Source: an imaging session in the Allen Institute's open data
# The picture on the screen sets how strongly running drives VIP cells

VIP interneurons in the visual cortex are known for switching on when a mouse runs. In this mouse they often did not. Twelve of them were watched while eight familiar photographs took turns flashing on a screen. With one photograph, running lifted the cells to an average of 37% above their resting fluorescence. With another, running at the same speed and with the same pupil size left them at 5%, close to silence. The cells largely agreed about which pictures let the running signal through.

The effect was easy to see because the mouse was impatient. It licked too early so often that the task kept postponing the next picture, and a single photograph could repeat for more than three minutes. Each picture became a lasting visual environment, within which the animal started and stopped running as it pleased.

## The circuit and the experiment

VIP cells are inhibitory neurons named for the vasoactive intestinal peptide they make. Other work shows that they mainly inhibit somatostatin (SST) interneurons, which in turn inhibit pyramidal cells. Active VIP cells can therefore release the cortex from inhibition. SST cells also inhibit VIP cells, so the two types compete. Running can favour either side: it boosts VIP responses to small stimuli and SST responses to large ones (Dipoppa et al., 2018, Neuron). High-contrast gratings drive SST cells and suppress VIP cells (Millman et al., 2020, eLife).

The cells described here lay 175 micrometres deep, in layer 2/3 of the primary visual cortex of a five-month-old female mouse. They expressed the calcium indicator GCaMP6f and were imaged in one plane, 31 times a second. Activity is given as the percentage by which fluorescence exceeded its resting level, and changes in activity as percentage points. Background signal inflates that level, so the percentages are underestimates, especially in dim cells. A silent cell reads about 2% because of noise. "Running" means faster than 5 cm/s and "still" means slower than 1 cm/s.

For an hour, a photograph flashed for a quarter of a second every three-quarters of a second, with grey in between. The mouse earned water by licking when the photograph changed. Occasionally a flash was omitted. She had seen these eight brightness-matched pictures in 21 earlier sessions. Five minutes of grey screen came before and after the task, followed by ten showings of a 30-second film.

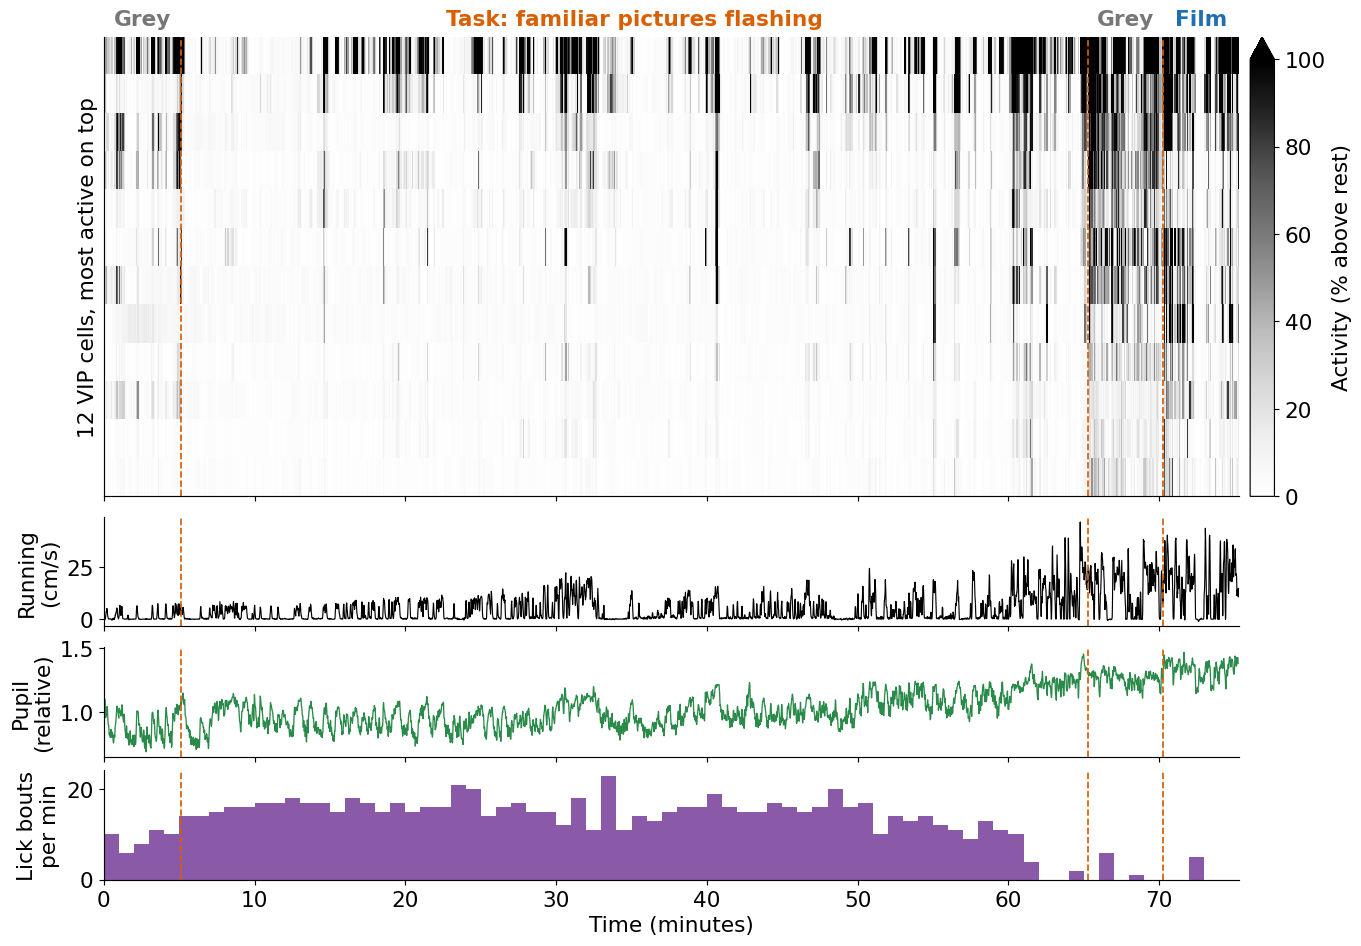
The figure shows the whole session, with one row per cell. The mouse licked almost by the clock, starting a bout about every 3.8 seconds, and so aborted 803 of 913 trials. The picture changed only 96 times, staying for a median of 20 seconds and at most 214. She was still using her eyes. While working, she answered 77% of changes, against 44% of repeats that came equally long after her last lick. Over the session she ran faster and her pupil widened, and she all but stopped licking for the last four minutes of the task.

## 1. Each picture sets its own level for the running response

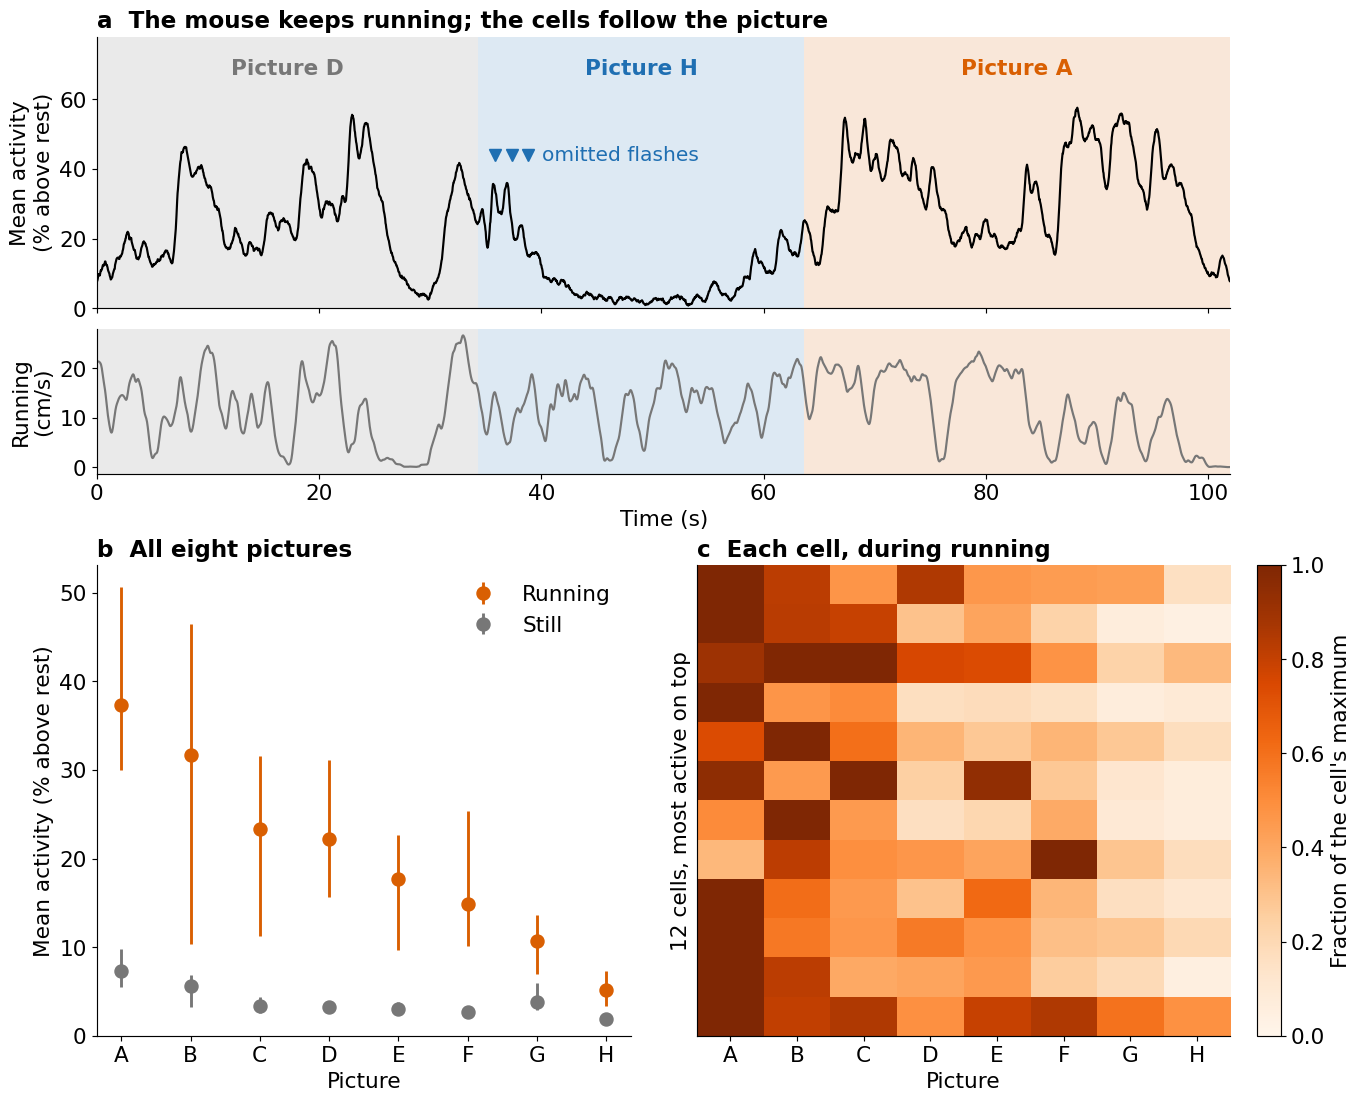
The pictures are lettered A to H here, by how much activity they allowed. The top panel shows a clear example: the mouse runs through three pictures in succession, and the cells fall quiet during H. Below it are the averages for the whole hour, with 95% intervals, and the preferences of each cell.

During running, mean activity ranged from 37% under A to 5% under H, a sevenfold difference (95% interval, five- to twelvefold). Speed averaged 12.3 cm/s under A and 11.6 under H, and pupil diameter differed by 2%. In the still mouse the same two pictures gave 7% and 2%. Running therefore added about 30 points under one picture and about 3 under the other, a contrast the indicator may exaggerate.

The cells shared their preferences. Ten of the twelve were least active under H, and seven were most active under A. The preference profiles of two cells typically correlated at 0.70.

Picking the extremes of eight pictures exaggerates a difference, but the pattern held on independent data. The profile from the first half hour predicted that of the second (r = 0.87). When the picture changed, activity moved in the direction predicted from the other appearances of those two pictures (rank correlation 0.48 over 96 changes). The effect of the picture survived allowance for speed, pupil, gaze, licking and time in the session (p < 0.001 against shuffled pictures), and was significant in eight cells individually. The pictures did not detectably alter how much the mouse ran. Stray fluorescence from the surrounding tissue differed between A and H by less than one point.

The influence of a picture also outlasted its flash. In the last 0.3 seconds of the grey gap, when the screen looked the same whatever the picture, firing inferred from the calcium signal was about twenty times lower under H than under A.

The probable mechanism is a contest between two inputs. Acetylcholine excites VIP cells during running (Fu et al., 2014, Cell), and the basal forebrain axons that supply it appear not to respond to visual stimuli (Yogesh and Keller, 2024, eLife). Each picture would add its own amount of local inhibition, plausibly from SST cells, which neighbouring VIP cells share. No special gating synapse is needed: a cell held far below threshold by H would simply fail to show the drive from running. A guess is that H places strong contrast on this patch of the visual field and A places little. The photographs were not available to test that.

## 2. Most pictures hold the cells below their grey-screen level

Does A excite the cells, or does H suppress them? The blank screen provides a reference. During running in the late grey period, activity averaged 51%. Moments from the last quarter hour of the task with matching speed and pupil size gave 28%. The few matched stretches under A gave 46%, nearly the grey level, and under H they gave 10%. Without the most active cell, even A fell short of grey, at 30% against 43%. At the population level, most of the difference between pictures is thus a difference in suppression.

The contrast was sharper when the mouse was still: 27% on late grey against 8% in matched moments of the task, with eleven of twelve cells higher on grey. Slow drift is an unlikely cause, because the same thing happened in reverse order at the start of the session. Matched running gave 35% on the opening grey screen and 16% in the first twenty minutes of the task. Stillness at that stage gave only 9% and 4%.

Suppression of VIP cells by familiar pictures is an established result in this task (Garrett et al., 2020, eLife). This session shows how unequal it can be among pictures that are all familiar.

Two observations complicate the account. Under A, the second most active cell fired about twice as much around the end of each flash as at other times, although it preferred the gaps under several other pictures. Some pictures therefore probably supply excitation as well. Also, the late rise in activity began with a sprint about 30 seconds before the flashes ended, so arousal probably contributed to it.

## 3. The population is usually quiet and occasionally fires together

Counting a cell as active when it was more than 25% above rest, no more than one cell was active for 80% of the task. That held even for 59% of the time spent running.

The quiet was broken by 33 episodes in which at least half the cells were active together. They lasted a median of 2 seconds and at most 15. This level of joint activity filled 2.9% of the hour, ten times what the same cells produced when shifted against one another by up to a minute, and three times what their shared dependence on speed, picture and time predicts. About 70% of it came in the last quarter hour. About half of all inferred firing fell in the busiest 5% of the task.

Running was almost required for these episodes, but was far from enough. Joint activity occupied 8% of running time and 0.2% of still time. Twelve episodes began under A and none under H. On the late grey screen, the rare state became the usual one and filled 75% of running time, against 21% on the opening grey.

Pairs of cells correlated at 0.46 on average, and still at 0.34 after allowing for speed, pupil, picture and time. An unmeasured common input could explain the remainder. So could the competition with SST cells: once a few VIP cells fire, they weaken the inhibition on their neighbours, which then join in. This session cannot separate the two.

## 4. A missing flash produces a late and uneven ramp

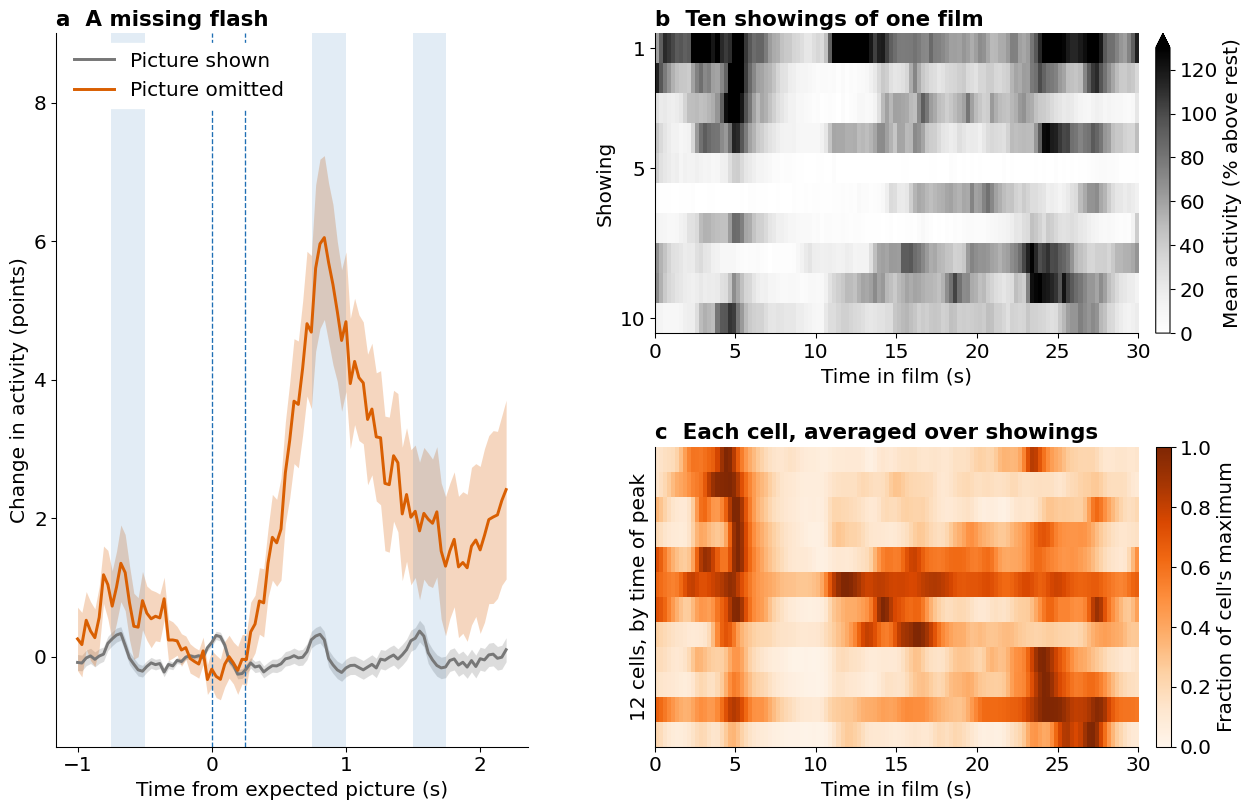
The left panel shows the average of 123 omitted flashes and its standard error, with blue bars marking the pictures that did appear. Nothing happened at the moment the picture was due. Activity began to climb about 0.4 seconds later and peaked at 0.84 seconds, roughly a tenth of a second after the next picture arrived. Over the half second around the peak it averaged 4.8 points above its starting level. Eight cells rose significantly (p < 0.01), two of them by 13 to 15 points. The ramp was present whether or not the mouse licked, and whether or not she ran.

Such ramps are well known in VIP cells (Garrett et al., 2020), but the smooth average is misleading here. The median omission added only 1.7 points, and the twelve largest responses supplied 62% of the total. Responses grew from 1.6 points in the first third of the omissions to 7.7 in the last. They averaged two to three times larger during running, but that rested on a few large events and was not statistically reliable.

The timing suggests recovery from suppression, cut short by the next flash, more than a signal of surprise. Three cells showed a miniature version in the average ordinary cycle, rising through the grey gap and falling after the picture. Electrical recordings in the same task likewise find that cortical firing ramps through an omission without a break (Nitzan and Buzsáki, 2025, Science Advances). Against the simplest form of this idea, the size of the ramp was unrelated to how suppressive the current picture was (rank correlation 0.03).

## 5. Changes and rewards barely register

The events that mattered most to the mouse did little to these cells. The average change of picture raised mean activity by 0.4 points over the next three-quarters of a second, which was indistinguishable from a repeat. One cell showed a small, consistent rise of about 4 points, even when the mouse did not lick.

The 59 rewards convincingly excited no cell. Mean activity fell by 2 points, mostly through one cell, as the mouse stopped to drink. Three cells rose by up to 3 points, but only as licking jolted the brain, which could hide a response that small.

This differs from the report that reward activates most VIP cells across the cortex during the early learning of an auditory task (Szadai et al., 2022, eLife). One guess is that water has become too predictable for this well-trained animal. Another is that the pictures hold the cells too far below threshold for a reward input to show.

## 6. The film quiets the cells together, but they peak in different scenes

The right panels above show the ten showings and each cell's average. Eleven of twelve cells followed the film reproducibly, with modest correlations of 0.16 to 0.37 between showings. Mean activity reached 70% around the fifth second, then fell to 10% between seconds 8 and 10.5, when every cell dropped below half its average.

The mouse tended to slow down at that point, which explains part of the dip. But counting only moments of running, the two passages gave 86% and 16%, at 29 and 21 cm/s. All eleven cells remained locked to the film after allowing for speed and pupil.

The peaks were less widely shared. Five of the eleven peaked near the fifth second, two at 14 to 16 seconds and four at 24 to 27. A cell's average time course correlated at 0.73 with its own in other showings, but at only 0.35 with another cell's. The simplest reading is that some scenes suppress the whole group, as H did, while each cell also receives visual input of its own.

The first showing was the strongest, averaging 91% against 34% for the other nine, and every cell exceeded its later average. Three later showings with similar running speeds reached only 37% to 50%. VIP cells are known to favour novel pictures (Garrett et al., 2020). The film also closed earlier sessions, but an abrupt change of scene may recruit the same input. With only one first showing, it could equally have been a startle.

## 7. Running affects individual cells very differently

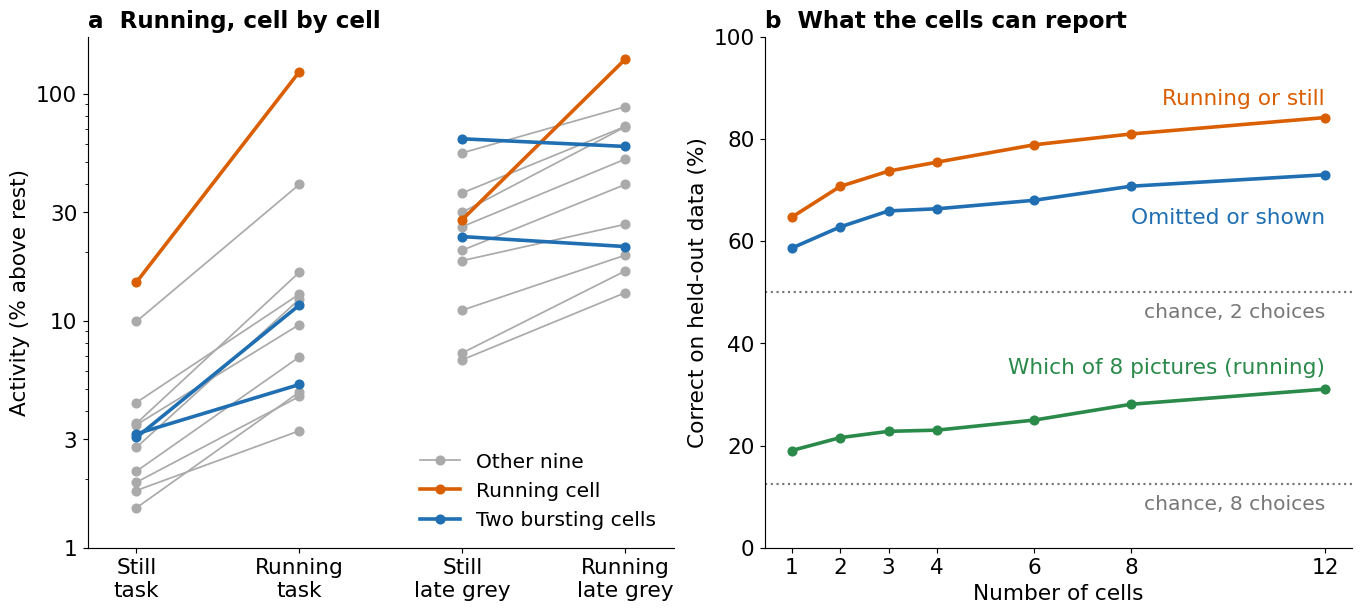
The left panel follows each cell from stillness to running, on a logarithmic scale. All twelve increased with running during the task, but their correlations with speed ranged from 0.11 to 0.56.

One cell, marked as the running cell, stood apart. It went from 15% when still to 125% when running, reaching half its rise about a second after the mouse set off. Helped by its brightness, it produced 58% of all the firing inferred during the task. When only one cell was active, it was this one 87% of the time. It was also the only cell that did not reliably follow the film, and the only one no more active on the late grey screen than in the matched task. Even so, it obeyed the pictures, reaching 209% under A and 33% under H. The population effect does not depend on it: the other eleven averaged 22% under A and 3% under H.

Two bursting cells lost their link to running on the late grey screen, where they fired in large, brief bursts regardless. One averaged 63% when still and 59% when running, and the other 23% and 21%. The second passed 50% only ten times in the task, yet reached 350% there and exceeded 500% during the film.

Part of the spread in size is optical, since the brightest cells gave the largest peaks (rank correlation 0.90). Beyond that, the cells probably differ in their balance of locomotor drive and visual inhibition, and in their distance from threshold. They might belong to different VIP subtypes, but nothing in this recording identifies them.

## 8. One good cell reports running, but twelve barely name the picture

The right panel shows how well random groups of cells could identify a condition, from less than a second of activity in held-out stretches of the task. An average cell told running from stillness 65% of the time, where chance is 50%. Four cells reached 75% and all twelve 84%. The running cell alone scored 82%, about as well as the other eleven together at 79%.

Omissions were detected 59% of the time from one cell and 73% from twelve. Changes were separated from repeats with similar licking only 58% of the time.

During running, one cell named the picture 19% of the time and twelve cells 31%, against a chance level of 12.5%. The same twelve separated a typical pair of pictures 70% of the time, and the two extremes, A and H, 99%. Pictures mostly move one shared level up or down, but that level alone named the picture only 22% of the time. The balance among the cells, with the shared level removed, scored 28%. Their smaller individual preferences therefore matter too.

## What this suggests about the circuit

In this patch of cortex, VIP activity depended jointly on what the animal was doing and on what it was seeing. Behaviour and time in the session predicted 36% of the variation in mean activity on held-out data, and adding the picture raised that to 45%. More than half remains unexplained.

If these cells disinhibit their neighbours as VIP cells do elsewhere, running does not apply one fixed boost through them. The boost would be strong for some scenes and nearly absent for others, in keeping with the proposal that VIP cells amplify weak stimuli (Millman et al., 2020). That step is an inference from twelve cells in one mouse, with no SST or pyramidal cells recorded. It makes a testable prediction: SST cells at this spot should rank the eight pictures in roughly the reverse order.

